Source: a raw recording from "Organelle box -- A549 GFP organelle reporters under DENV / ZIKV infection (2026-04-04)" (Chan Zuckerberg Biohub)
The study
Live A549 human lung adenocarcinoma cells, each well carrying one GFP-tagged organelle marker, were imaged in 3D every 6 h on a spinning-disk confocal in uninfected, Dengue-infected and Zika-infected wells. For this marker there is one well per condition, with 9 fields each.

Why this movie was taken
It is one field of the Zika-infected well (D3), from a collection comparing organelle reporters across conditions; it was not chosen for what it shows. Left panel: GFP-tagged EDC4, a marker for P-bodies, as a maximum projection that may not span the cells' whole depth (gamma 0.7, fixed contrast; the brightest parts can saturate). Right panel: label-free phase of the same field, one plane, reconstructed from brightfield. Scale 0.352 µm per pixel. There are only 5 frames, at 0, 6, 12, 18 and 24 h after the first; filming began a few hours after virus was added, and the exact delay and dose are not given. No channel reports which cells are infected. Cells can move, divide or detach unseen between frames. Bleaching, drift and focus are uncorrected. Fields of one well may overlap and are not independent replicates.

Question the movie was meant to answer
In a well given Zika virus, do the EDC4-GFP signal and the cells' appearance in phase change over 24 h, and if so, how and in which cells?

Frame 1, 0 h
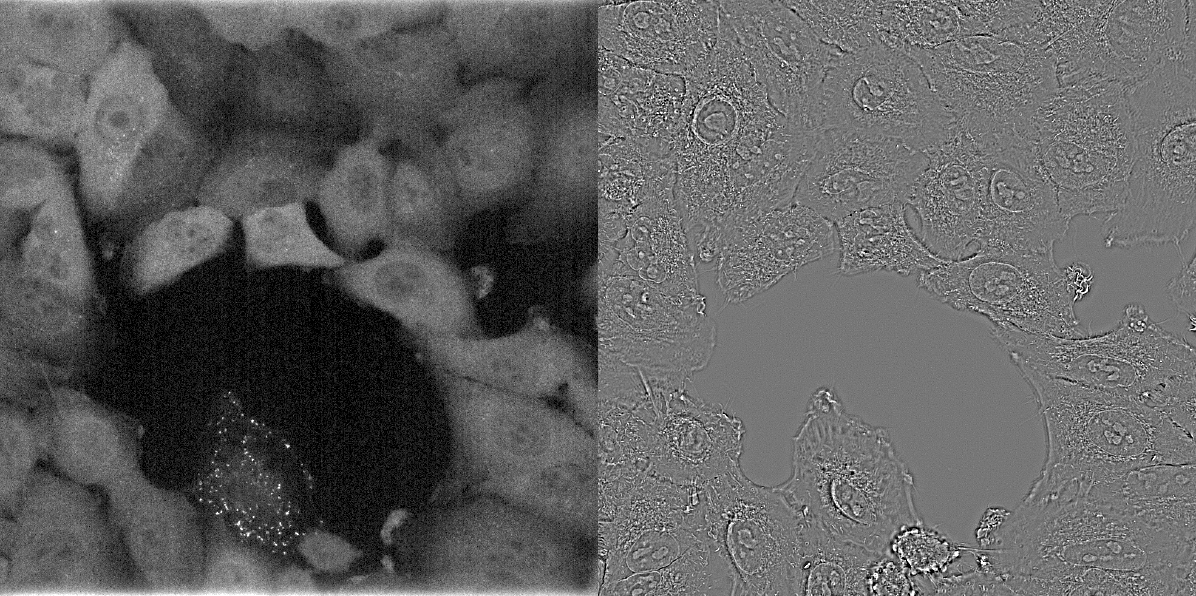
These are A549 lung epithelial cells carrying GFP-tagged EDC4, a scaffold of the mRNA-decapping machinery. EDC4 links DCP1 and DCP2 and normally concentrates in P-bodies, cytoplasmic condensates of untranslated mRNA and decay factors that exchange with a soluble pool. Zika copies its RNA genome on remodelled ER membranes. In other work, flaviviruses disrupt P-bodies or divert their proteins, and a viral RNA fragment stalls the exonuclease XRN1 [PMC3939463]. The movie asks whether EDC4 redistributes, and whether cells sicken, as infection advances.

A few hours after virus addition, the layer is mostly flat, spread cells with intact nuclei and clear nucleoli, bordering a cell-free gap. Most cells hold EDC4-GFP as a diffuse pool, excluded from nucleoli, with few or faint puncta and levels that differ between neighbours. One cell protruding into the gap is the exception: it has about 80 bright puncta reaching its edges over a dim diffuse background. These could be EDC4 condensed into P-bodies, but their number and peripheral spread also allow stress, aggregation or autofluorescent vesicles. An uninfected field at the same time point has the same diffuse majority and a dim, punctate cell of the same kind, so neither pattern needs virus. Beside the punctate cell, rough, rounded bodies could be dying cells, debris or cells rounding to divide. Uninfected fields also start with such bodies, so they cannot be blamed on Zika.

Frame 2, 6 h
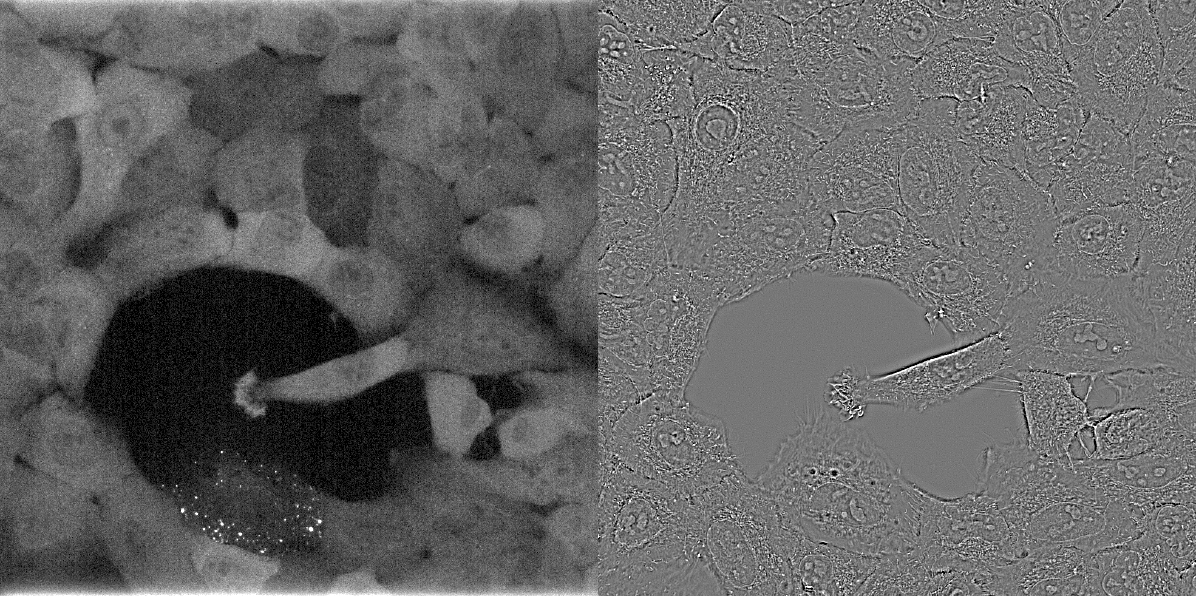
The layer is still behaving like healthy, motile epithelium: cells are moving into open space, with no wave of rounding or detachment. Neighbours have closed most of the smaller space to one side and reshaped the main gap's border, cutting cell-free area from roughly 16% to 9% of the field. A narrow, elongated cell now reaches into the gap. At its tip, a crumpled, EDC4-GFP-filled band joined to the cell is probably its own ruffling leading edge, since migrating cells in uninfected fields carry the same folded fronts. Nearby compact cells, one trailing thin retraction fibres, look brighter, probably because they are thicker; a recent division is possible but was not seen.

EDC4 remains diffuse in nearly all cells, and the faint puncta seen earlier are, if anything, harder to find. With so few P-bodies visible at the start, viral dispersal would be hard to detect here. What is apparently the same punctate cell has spread wider and flatter, keeping many bright spots, now mostly toward its rear and sides. Surviving and spreading argues against imminent death, and persistent spots against a brief stress response, but neither identifies the puncta or shows infection.

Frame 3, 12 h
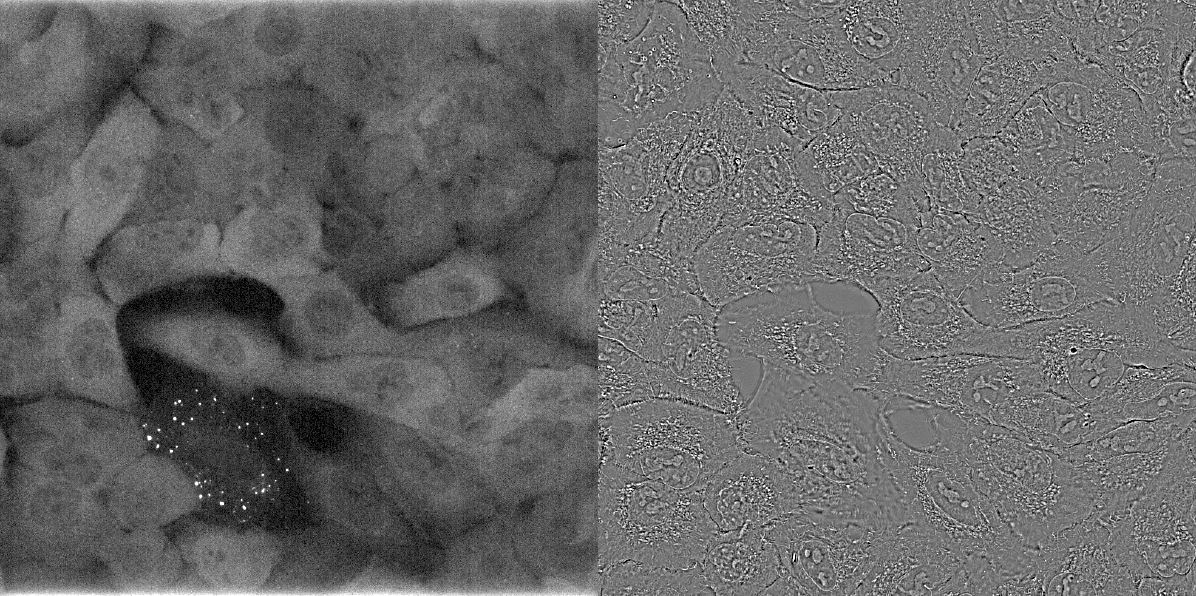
The epithelium is closing its gap by migration and spreading, so these cells still have working adhesion and actin machinery 12 h into filming. A broad cell, probably the elongated one flattened out, now spans most of the opening and leaves only small bare pockets. Its thin margins show in phase but carry almost no EDC4-GFP, as expected when little cytoplasm lies in the light path. The crumpled band at its tip is gone, as expected if a folded, ruffling front has spread into a flat lamella. The compact cells beside the gap are no longer distinct as bright, raised bodies, which fits the idea that thickness made them bright. Uninfected fields also fill their gaps over these hours, so closure is ordinary A549 behaviour and no sign of infection.

EDC4 stays diffuse elsewhere, with no convincing new puncta. The punctate cell is still spread and keeps about 50 bright spots, redistributed around its nucleus; the faintest look fewer, which could mean merging, dissolution or a focus change. Spots visible for 12 h point to a lasting state of this cell, not a newly spreading response. With no infection marker, a healthy-looking layer could mean few infected cells or infection without visible damage.

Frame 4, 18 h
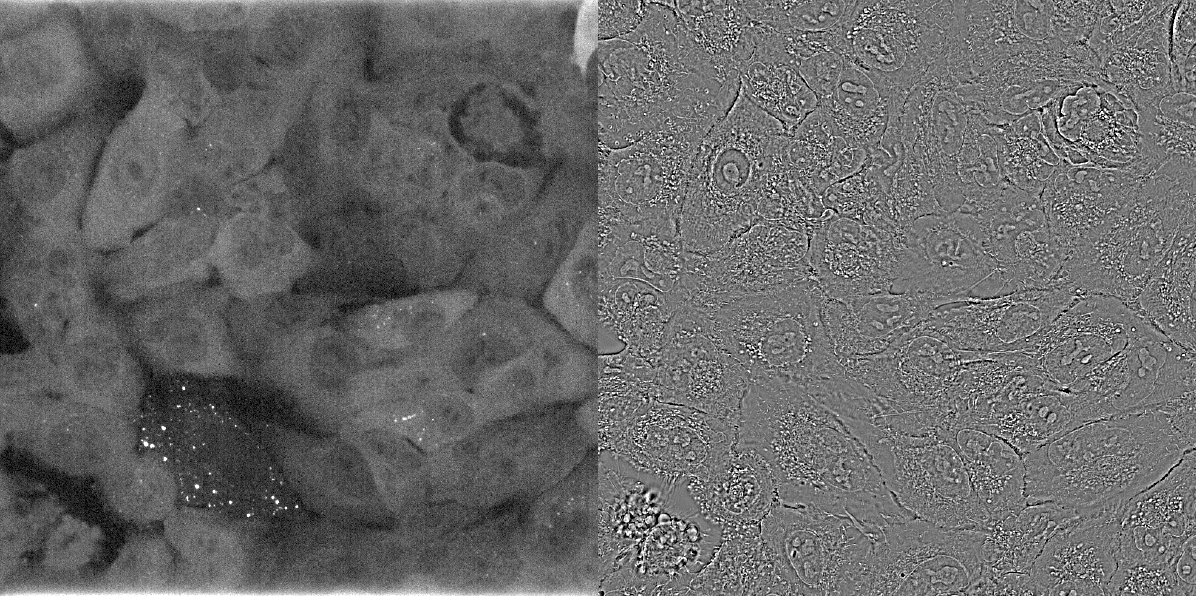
The layer now shows its first clear injury, while most cells remain spread and have nearly finished closing the original gap. At the field's edge, near the punctate cell, flat cells of 12 h have become a mass of two lobed bodies that blebs in phase, pulls away from its neighbours and keeps diffuse EDC4-GFP. This suggests dying cells whose cortex is failing but which have not lost all their cytoplasm. Farther across the layer, a compact cell about 25 µm wide is ringed by a scalloped, EDC4-free space: retraction, vacuoles or engulfment by a neighbour could each explain it. Zika can kill and vacuolate cells, but with no infection marker, ordinary death remains possible.

EDC4-GFP puncta now appear in several other cells, notably fine spots in one cell and a bright cluster in another, both beside the closed gap. Outside the long-lived punctate cell the count rises from under 10 at 12 h to about 40, while three uninfected fields stay near 10. New P-body assembly, stress condensates or vesicles, or a shift in cell height or focus, could account for them, and one field cannot make this an effect of virus. The original punctate cell stays spread with dozens of spots. Its uninfected counterpart does too, so puncta alone do not foretell prompt death.

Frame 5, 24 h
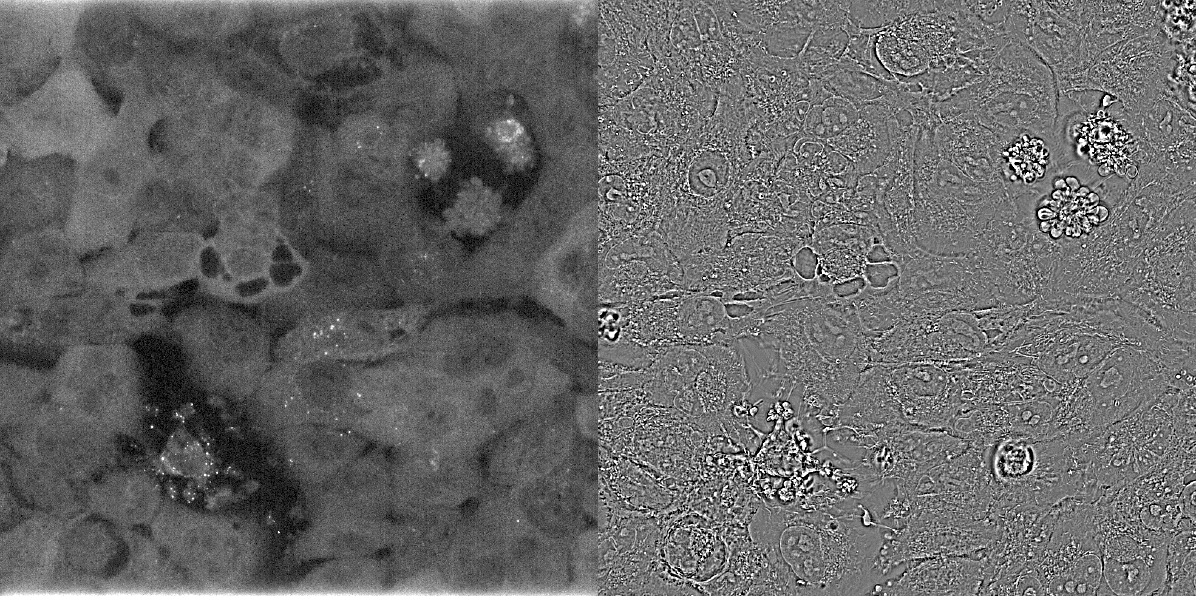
Death and vacuolation have spread to several cells, while most of the layer stays flat with diffuse EDC4. The ringed compact cell of 18 h has given way to three blebbed bodies in an EDC4-poor clearing. They look apoptotic, and at roughly 15–24 µm each they are more likely several dying cells than pieces of one. The ring at 18 h was probably an early sign of injury. The blebbing mass at the field's edge is gone; near its place lies a compact body inside a dark crescent, so detachment and engulfment by a neighbour are both possible.

The long-lived punctate cell has apparently collapsed into a blebbed mass, its spots now packed around a compact body. Similar punctate cells in uninfected fields are still spread at this time, so the puncta do not by themselves explain its death. Puncta persist in a few spread cells at about the 18 h number, without layer-wide P-body assembly or loss.

One cell above the closed gap, flat and intact at 18 h, has smooth-edged, EDC4-free compartments up to about 10 µm wide around its nucleus, outlined in phase too, suggesting fluid-filled vacuoles. A chain of similar spaces lies beside it, and another compact cell is bordered by dark crescents. Zika drives ER-derived vacuolation in other cells [PMC7697661], and three uninfected fields show neither blebbed corpses nor such multi-compartment vacuolation now, whereas another field of this Zika well shows both. Infection is therefore a likely cause, but with one well per condition and no infection marker, a well effect or stress remains possible.

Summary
EDC4 is an mRNA-decapping scaffold that exchanges between the cytosol and P-bodies, so a shift between diffuse and punctate signal could report altered mRNA handling. At 0 h nearly all cells hold it diffusely, with few or faint puncta; one cell at the gap edge has about 80 bright spots over a dim pool. From 0 to 12 h the A549 layer behaves as a motile epithelium: one cell reaches into the gap by 6 h, probably behind a ruffling front, a broad cell spans it by 12 h, and by 18 h closure is nearly complete. Injury then becomes clear: at 18 h one mass blebs and a compact cell is ringed by an EDC4-free space, while puncta appear in a few other spread cells. By 24 h that compact cell's place holds three blebbed bodies, the original punctate cell has apparently collapsed, and another cell has large perinuclear vacuoles. Most cells remain flat with diffuse EDC4.

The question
This movie answers partly. EDC4-GFP changes only in a minority of cells. The long-lived punctate cell is no virus effect on its face, because uninfected fields contain dim, punctate cells of the same kind. Outside it, puncta rise from under 10 at 12 h to about 40 at 18 and 24 h, while three uninfected fields stay between roughly 5 and 20 throughout; the rise is in a few cells of one field. No layer-wide P-body loss or assembly is seen. Diffuse EDC4 with sparse puncta is also the uninfected baseline, so dispersal would be hidden, and bleaching or focus prevents reading slow changes in diffuse level. Phase appearance changes more clearly. Gap closure also occurs in uninfected fields. Blebbing at 18 h, then more death with large vacuoles at 24 h, has no match in three uninfected fields at 24 h but recurs in a second field of this Zika well. That supports Zika as a likely cause of the late injury, but with one well per condition and no infection marker it is not proof, and the injured cells cannot be called infected.

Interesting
First, the long-lived punctate cell has a diffuse pool about half as bright as its neighbours', and so do the punctate cells of uninfected fields. EDC4 may be drawn into condensates, or expression may be low and the spots autofluorescent vesicles. I am confident of the pattern and that it does not need virus, not of its cause. Staining for DCP1A, G3BP1 and LAMP1, imaging an empty channel, and photobleaching spots would separate these.

Second, EDC4-free crescents or compartments recur around compact bodies at 18 and 24 h. Some could be cell-in-cell structures with an engulfing vacuole, others ER-derived or macropinocytic vacuoles, or simple retraction. My confidence in any one is low. Membrane and ER markers, extracellular dextran, viral envelope staining and 3D imaging every few minutes would help.

Third, new puncta and injury both first appear at 18 h, yet mostly in different cells. The spotted cells beside the closed gap are still spread at 24 h. They could be responding to stress or infection, or simply be better in focus. My confidence that the two are linked is low. Staining the same cells for viral envelope, DCP1A and cleaved caspase-3 after filming would test this.

